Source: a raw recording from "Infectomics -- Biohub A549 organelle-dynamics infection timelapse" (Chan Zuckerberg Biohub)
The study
Live A549 human lung adenocarcinoma cells carrying a fluorescent organelle reporter were imaged in 3D over time on Mantis, a combined label-free and light-sheet microscope, to record organelle dynamics with and without viral infection. With this marker, uninfected wells and wells given dengue virus at MOI 5 were filmed.

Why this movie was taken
It is one of eight uninfected control fields (no virus or vehicle added), for comparison with the dengue fields; nobody selected it for an event. Top panel: fluorescence, green = SEC61B (endoplasmic reticulum). The listed viral sensor (magenta) shows only background in this well, so these cells appear to lack it. Bottom panel: label-free phase of the same field, one plane. 125 frames, 10 min apart, from 4 h to 24.67 h after other wells of the plate were infected (taking the archive's clock as the first frame); 0.189 µm per pixel. The fluorescence is a projection that may not span the cells' full depth, with fixed contrast and gamma 0.7; the brightest parts can saturate. Bleaching, drift and focus were not corrected. Other B1 fields may overlap this one.

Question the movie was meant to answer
In uninfected cells, what happens over about 20 h to ER distribution and signal, and to cell shape, position, division and survival?

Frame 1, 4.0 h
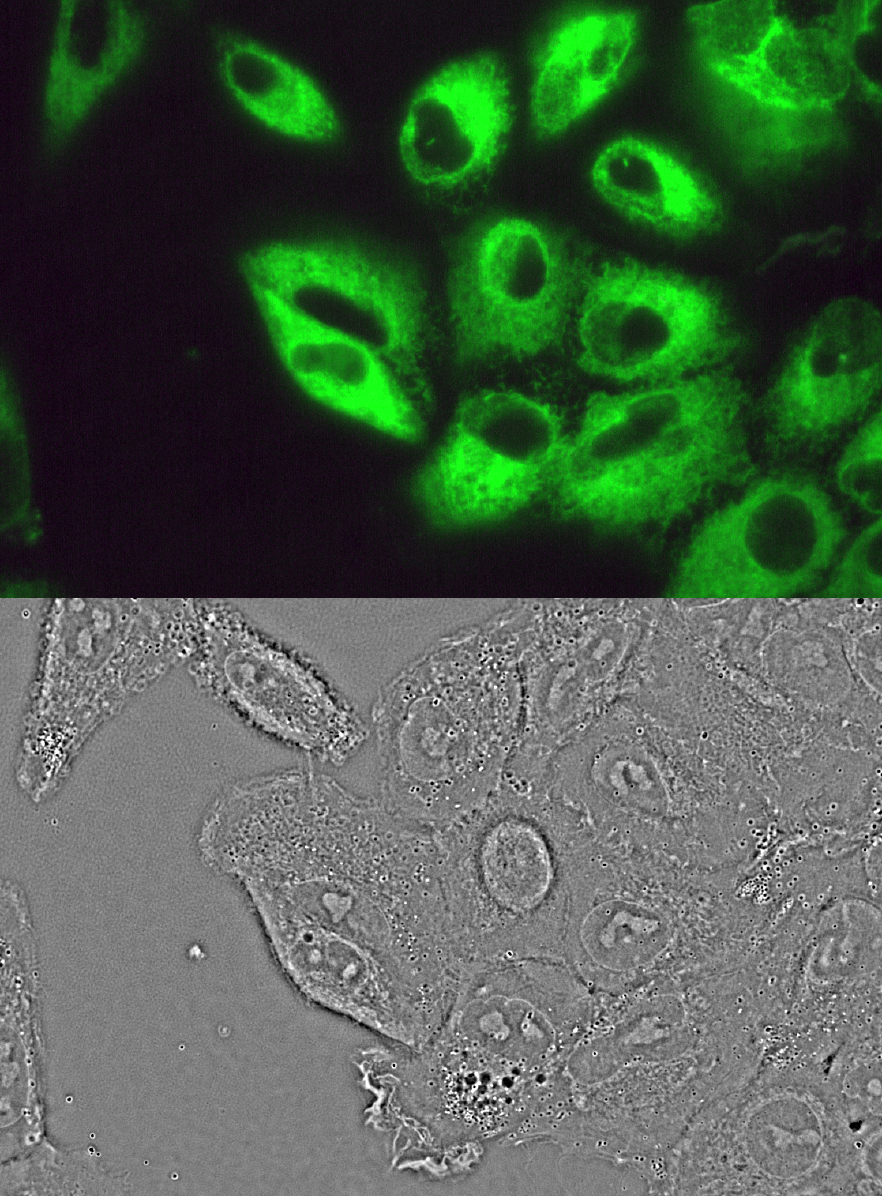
These are A549 cells, a lung adenocarcinoma line of alveolar epithelial origin, growing as a loose island beside bare substrate. The reporter, SEC61B, is a tail-anchored subunit of the translocon, the channel that feeds new secretory and membrane proteins into the ER, so it outlines ER membrane. In cultured cells generally, this membrane is one continuous system: the nuclear envelope, dense perinuclear ER and a peripheral network of tubules that motors and microtubules keep remodelling. Dengue replicates on ER membranes, so these uninfected cells set the baseline for ER layout, motility, division and survival.

The cells now look healthy, spread and mostly in interphase, with flat nuclei and prominent nucleoli in phase. ER rims the unlabelled nuclei, piles up densely on one side of many of them, and thins to a lacy network toward the margins. Short bright marks within some nuclei are probably nuclear envelope folds. Signal differs between neighbours, probably through reporter expression and cell thickness. One cell beside the gap holds dark, refractile granules, perhaps lipid droplets or lysosomes, and the bright folds at its free edge may be membrane ruffles. A central cell's nucleus is coarse-grained without distinct nucleoli while its envelope ER remains, suggesting prophase; later frames can test that.

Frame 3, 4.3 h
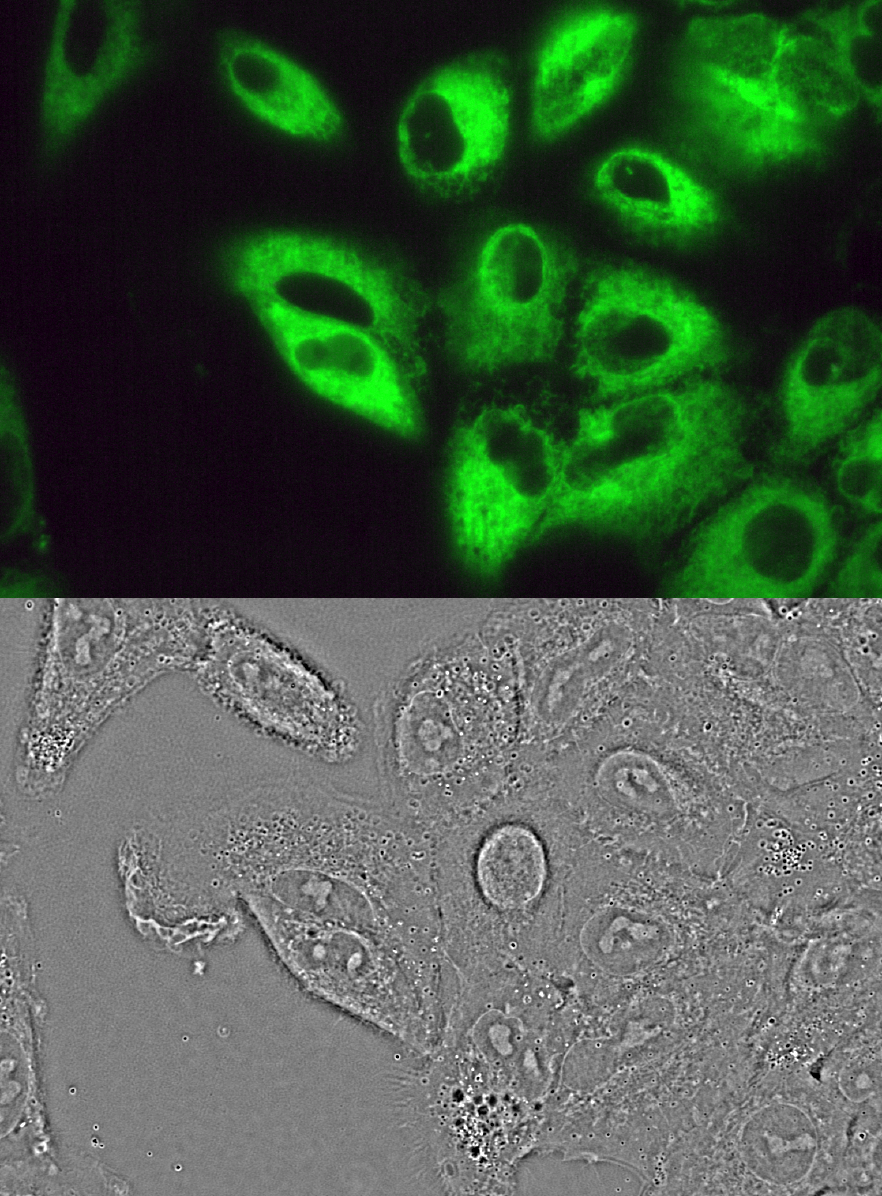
The cells at the island's edge are changing direction, with protrusion switching on and off within 10 to 20 minutes. The granule-bearing cell loses the ruffles on its gap-facing side and leaves thin radiating strands, probably retraction fibres. Its ER-rich body and granules shift along the island's edge, and its nucleus goes from smooth to indented, probably squeezed as the cell body is pulled round. Meanwhile, the upper cell of the neighbouring pair pushes a new ruffled lamella into the gap by 4.2 h and extends it further by 4.3 h. Its dense ER stops well short of the ruffle, as expected if actin drives the leading edge and ER tubules follow later along microtubules.

The central cell still lacks distinct nucleoli, and its nucleus is rounder with a sharper phase edge. SEC61B still rims it continuously, so the nuclear envelope appears intact. This strengthens the case for prophase, but mitotic entry is not yet shown.

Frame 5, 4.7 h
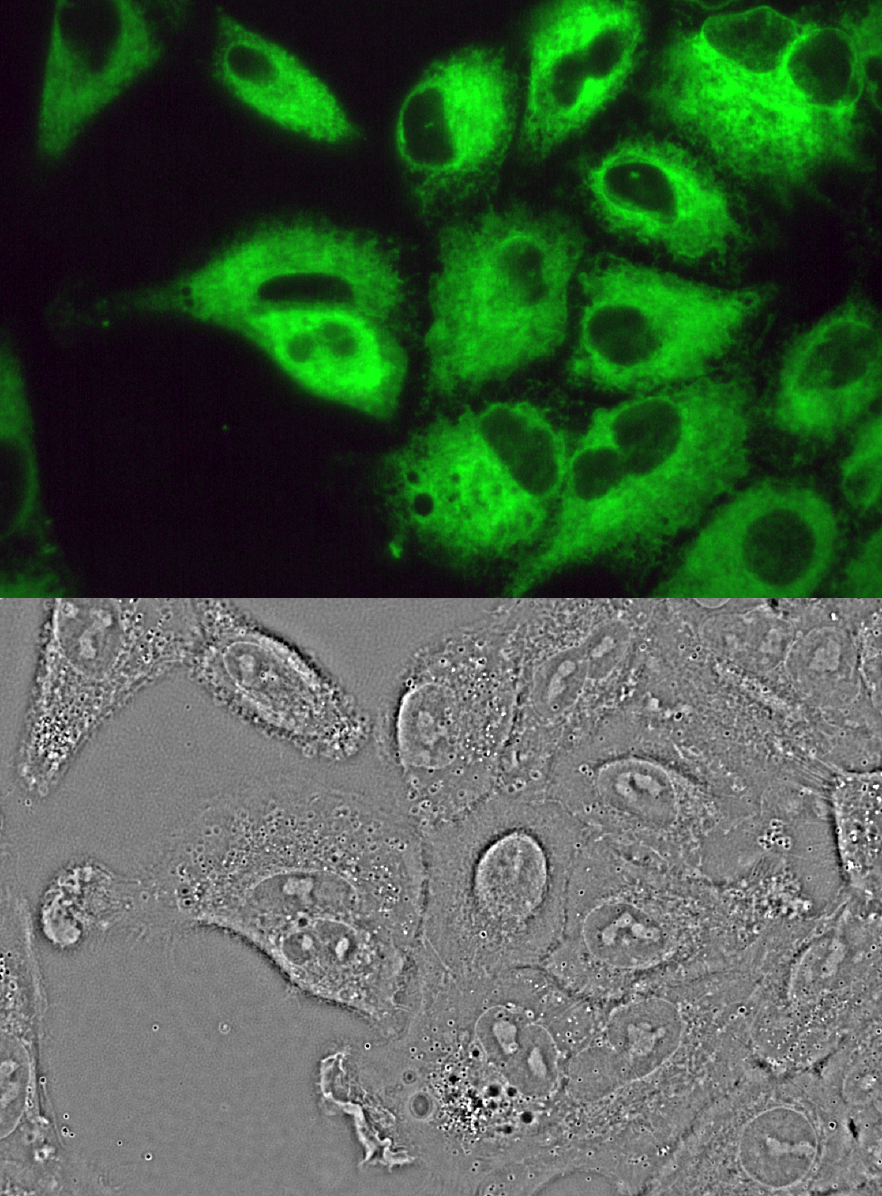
The two cells at the gap are still switching their protrusions on and off. The granule-bearing cell raises a new ruffle on its gap-facing side by 4.5 h and enlarges it by 4.7 h, while its ER spreads that way and its nucleus regains a smoother outline, as if the earlier squeeze was elastic. Round holes now open in its ER just behind the ruffle, the largest matching a ring in phase. These are probably macropinosomes formed by closing ruffles, though other vacuoles are possible.

The upper cell of the pair has narrowed its broad lamella to a stalk with a ruffled tip, and ER now tapers into the stalk, fading before the tip. This fits the expected lag of ER behind the leading edge.

The central nucleus still lacks distinct nucleoli, and its SEC61B rim becomes patchy under a haze of ER. That could be early envelope breakdown, but the phase edge persists, the cell stays flat, and a focus shift could also blur the rim, so mitotic entry remains unproven.

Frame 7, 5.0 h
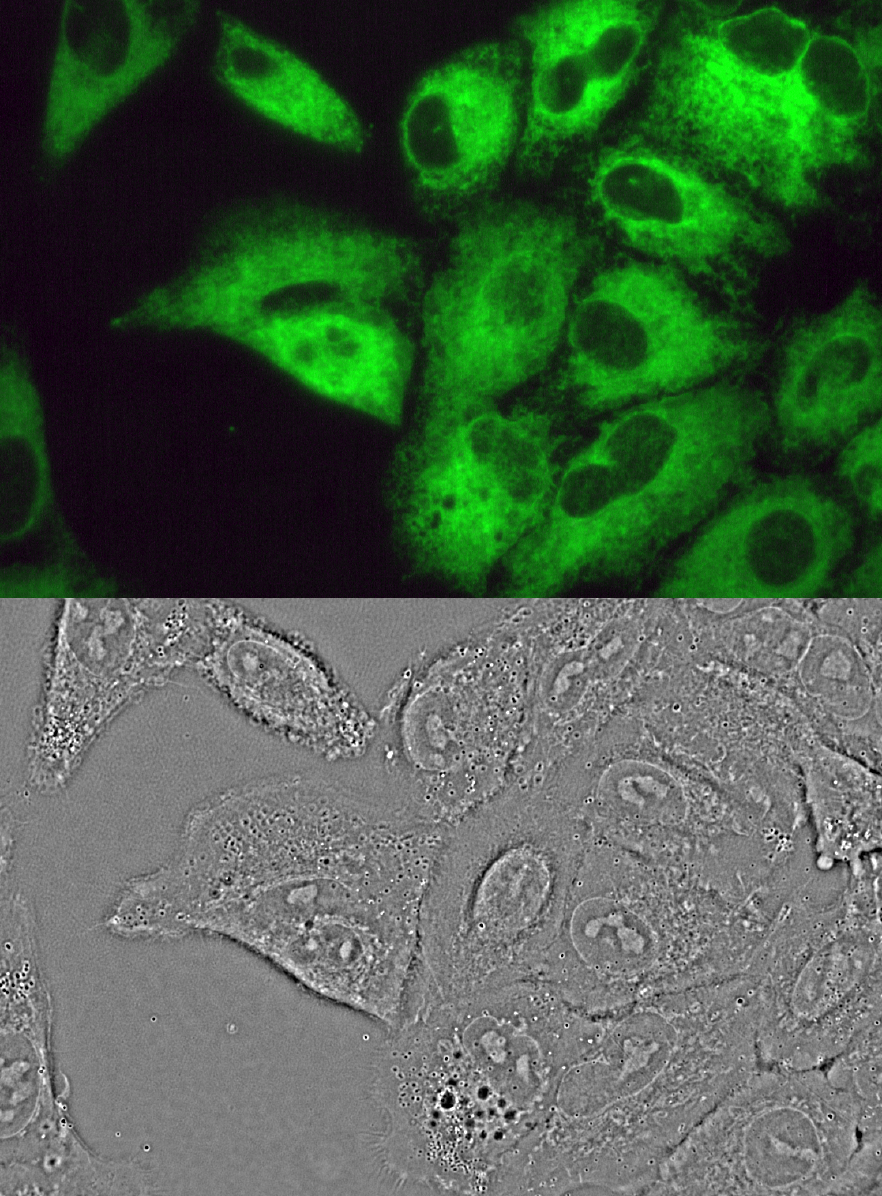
Both gap-facing cells withdraw their protrusions, and the remaining margin flattens. The upper cell of the pair pulls its ruffled tip back by roughly 10 µm in 20 minutes, leaving a tapered point that ER now nearly fills. The lag closed because the membrane retreated toward the ER, more than because ER advanced. A thin lamella persists along this cell's upper margin, still ahead of its dense ER.

The granule-bearing cell's ruffle shrinks by 4.8 h and has given way to a flat, fine-spiked margin by 5.0 h. Its ringed vacuole is no longer distinct, and the main ER hole now matches a dark granule farther in. The vacuole may have shrunk, matured or moved inward, but some ER holes are simply granules excluding membrane.

The central cell remains flat, with its nucleus elongating and its phase edge intact. ER haze also veils the granule-bearing cell's nucleus despite its clear nucleoli, so overlying ER or focus probably explains the patchy rim, which weakens the prophase case.

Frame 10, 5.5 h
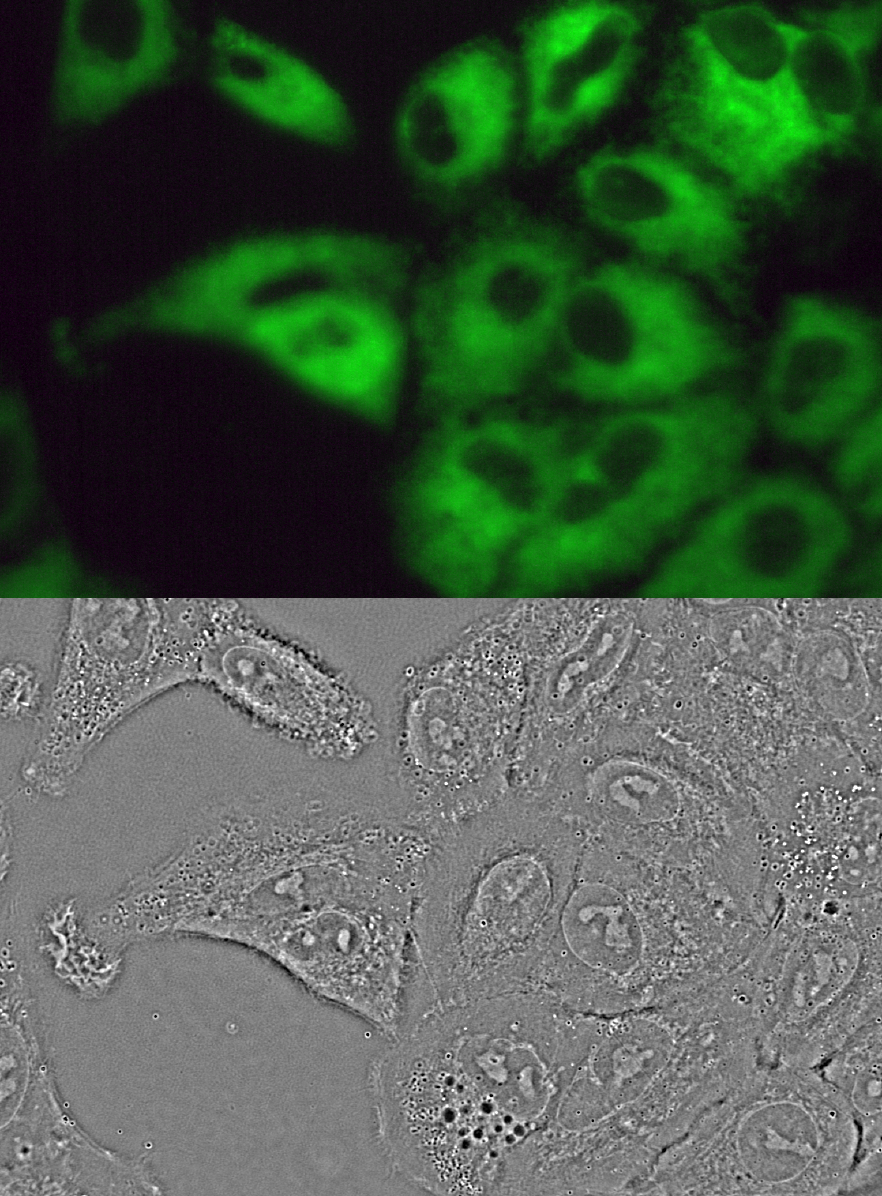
The upper cell of the gap-facing pair re-extends the protrusion it had just withdrawn, polarising toward the gap. A small ruffle appears at its tip by 5.2 h, then grows into a large ruffled head on a stalk by 5.5 h, roughly 10 µm ahead of the old tip. Its upper lamella narrows meanwhile, as if membrane and actin were redirected to one front. Faint SEC61B signal now reaches the head, so some ER probably follows within 20 minutes, although thick ruffles could also add haze.

At the island's inner side, a cell with almost no SEC61B signal replaces its sharp ruffled edge with flat, granular cytoplasm, and its nucleus comes into view; it probably expresses little reporter.

The central nucleus stays flat and enclosed after 1.5 h, and its ER haze clears, so the earlier prophase suggestion is probably wrong. The ER's lost tubular detail at 5.5 h is field-wide defocus, not remodelling.

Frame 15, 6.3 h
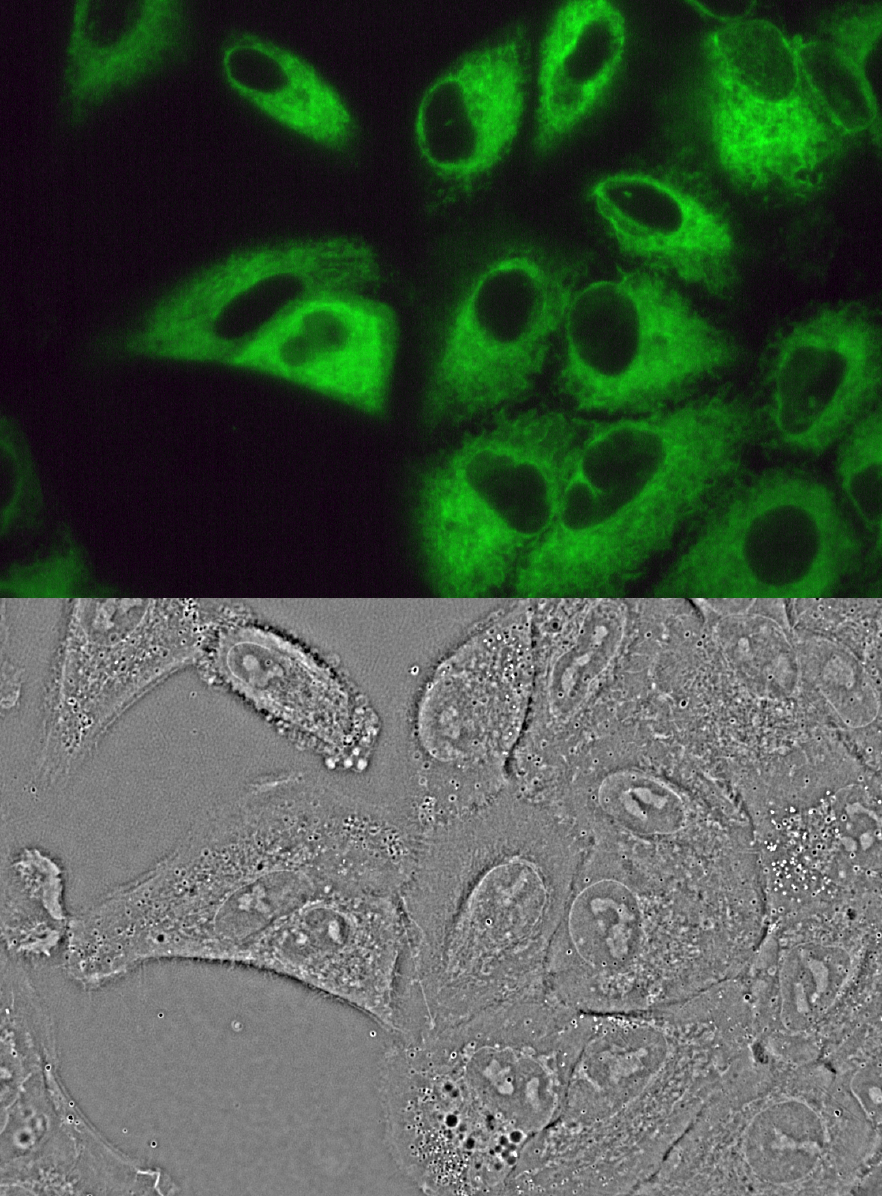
The upper gap-facing cell turns its re-extended protrusion into a broader, quieter one. Its large ruffle collapses within 10 minutes, yet the tip slips back only about 4 µm by 6.3 h, and granular cytoplasm fills the former stalk. Part of the front was therefore probably anchored by adhesions. The dense ER still tapers short of the tip, so the faint SEC61B signal at 5.5 h may have been ruffle haze rather than ER moving in. Another ruffled front enters the gap from outside the field at about 6.0 h and reaches this tip by 6.3 h without evident SEC61B signal; its parent cell is not visible.

At the top of the gap, the spindle-shaped cell gathers refractile beads at one end, possibly blebs or vesicles left by retraction; its ER and nucleus look intact.

One lower-island nucleus keeps a deep, SEC61B-lined cleft from 5.7 to 6.3 h, supporting a lasting envelope fold or lobed nucleus. The central nucleus now shows nucleolus-like bodies inside an intact rim, further evidence against prophase.

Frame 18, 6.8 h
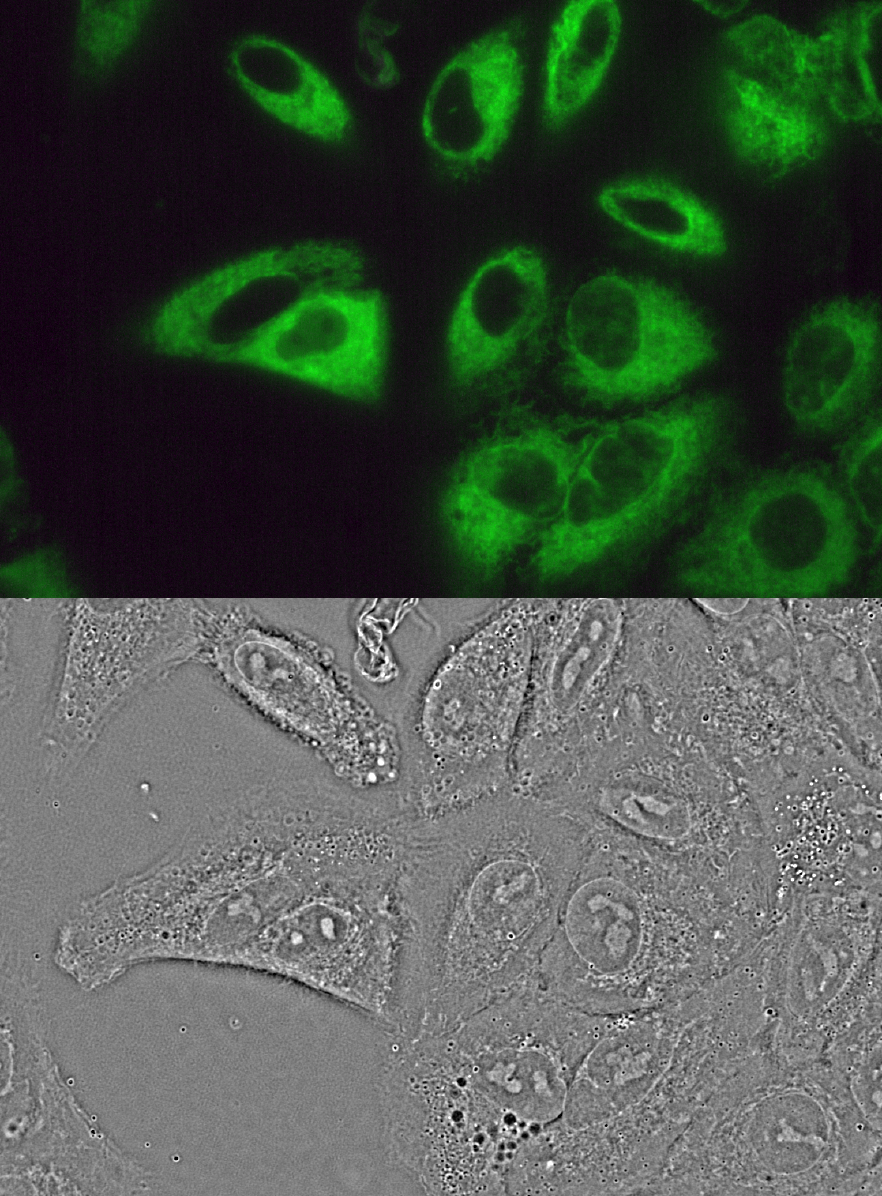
The cells at the gap keep exploring without committing to sustained migration. The off-field cell's ruffled front leaves the field by 6.5 h, and the upper cell of the pair then creeps only about 2 µm further, keeping a blunt, quiet front. Contact may have provoked the withdrawal, but spontaneous retraction fits too. The spindle-shaped cell lengthens by roughly 5 µm toward its neighbour. Its beads now lie spread within the tapering end, making detached retraction vesicles less likely than blebs or internal vesicles.

At 6.8 h a folded structure appears between these two cells, probably a ruffle from an off-field cell. Faint SEC61B-channel signal follows its folds, so ruffles can carry such signal, through ER, autofluorescence or simple thickness.

Peripheral ER dims in the flat cells while haze covers their nuclei, yet their phase outlines hold; the light sheet probably samples higher, so this is not ER retraction. The clefted nucleus persists, and no cell divides or dies.

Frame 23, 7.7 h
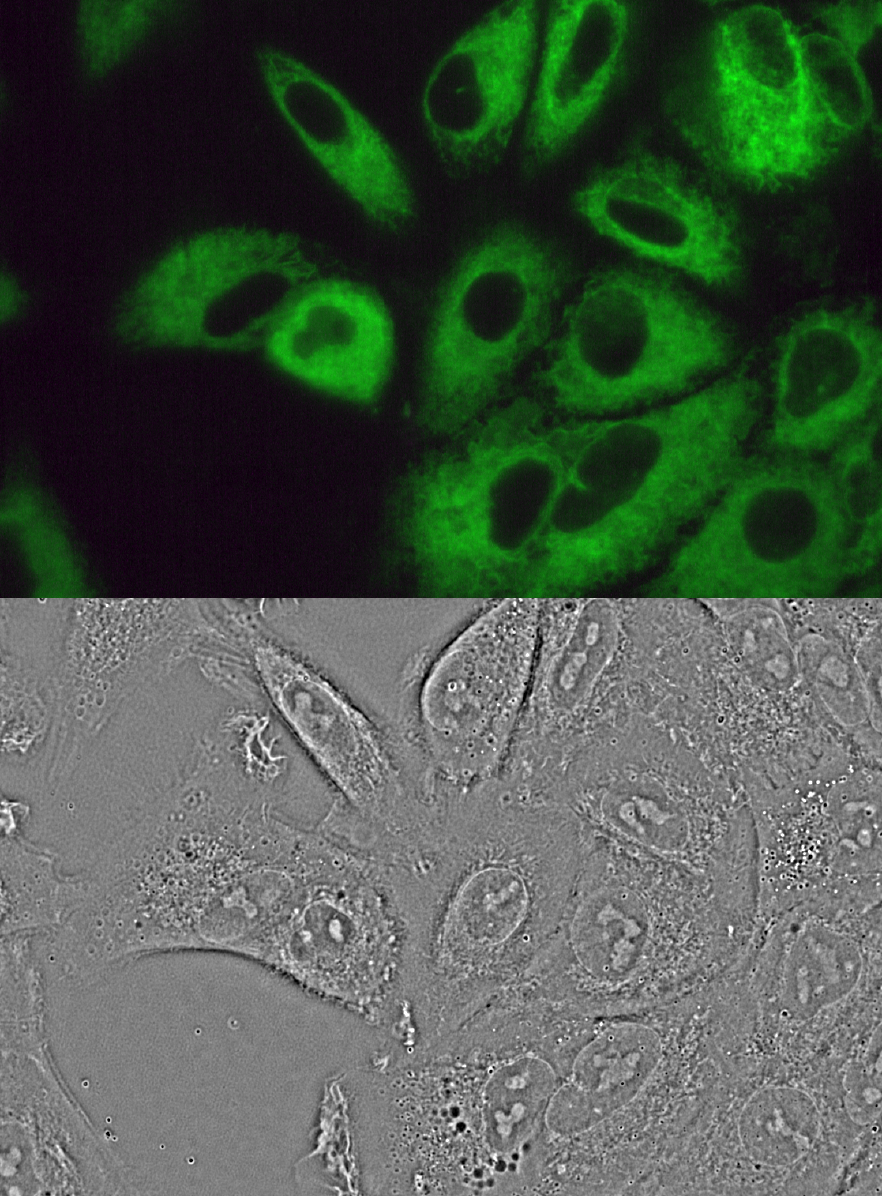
The spindle-shaped cell now migrates as a whole, beyond the earlier back-and-forth probing. Its nucleus travels about 10 µm toward its neighbour, its ER fills the advancing taper, and fine strands remain at the rear, as expected when old adhesions yield slowly. Its end beads disappear by about 7.3 h, so they were transient, more like blebs or vesicles than stable granules.

The upper cell of the gap-facing pair loses its narrow protrusion between 7.0 and 7.2 h, then spreads as a broad, granular lamella while its ER changes from a wedge to a rounded fan. Its lower neighbour pulls in its trailing corner between 7.5 and 7.7 h. Its nucleoli persist, favouring local contraction over mitotic rounding.

The granule-bearing cell's nucleus becomes scalloped by 7.2 h and smooth by 7.5 h, again suggesting an elastic response. The neighbouring cleft persists. Peripheral ER returns as several nuclei clear, supporting the earlier focus explanation, though cell flattening may contribute. No visible cell divides or dies.

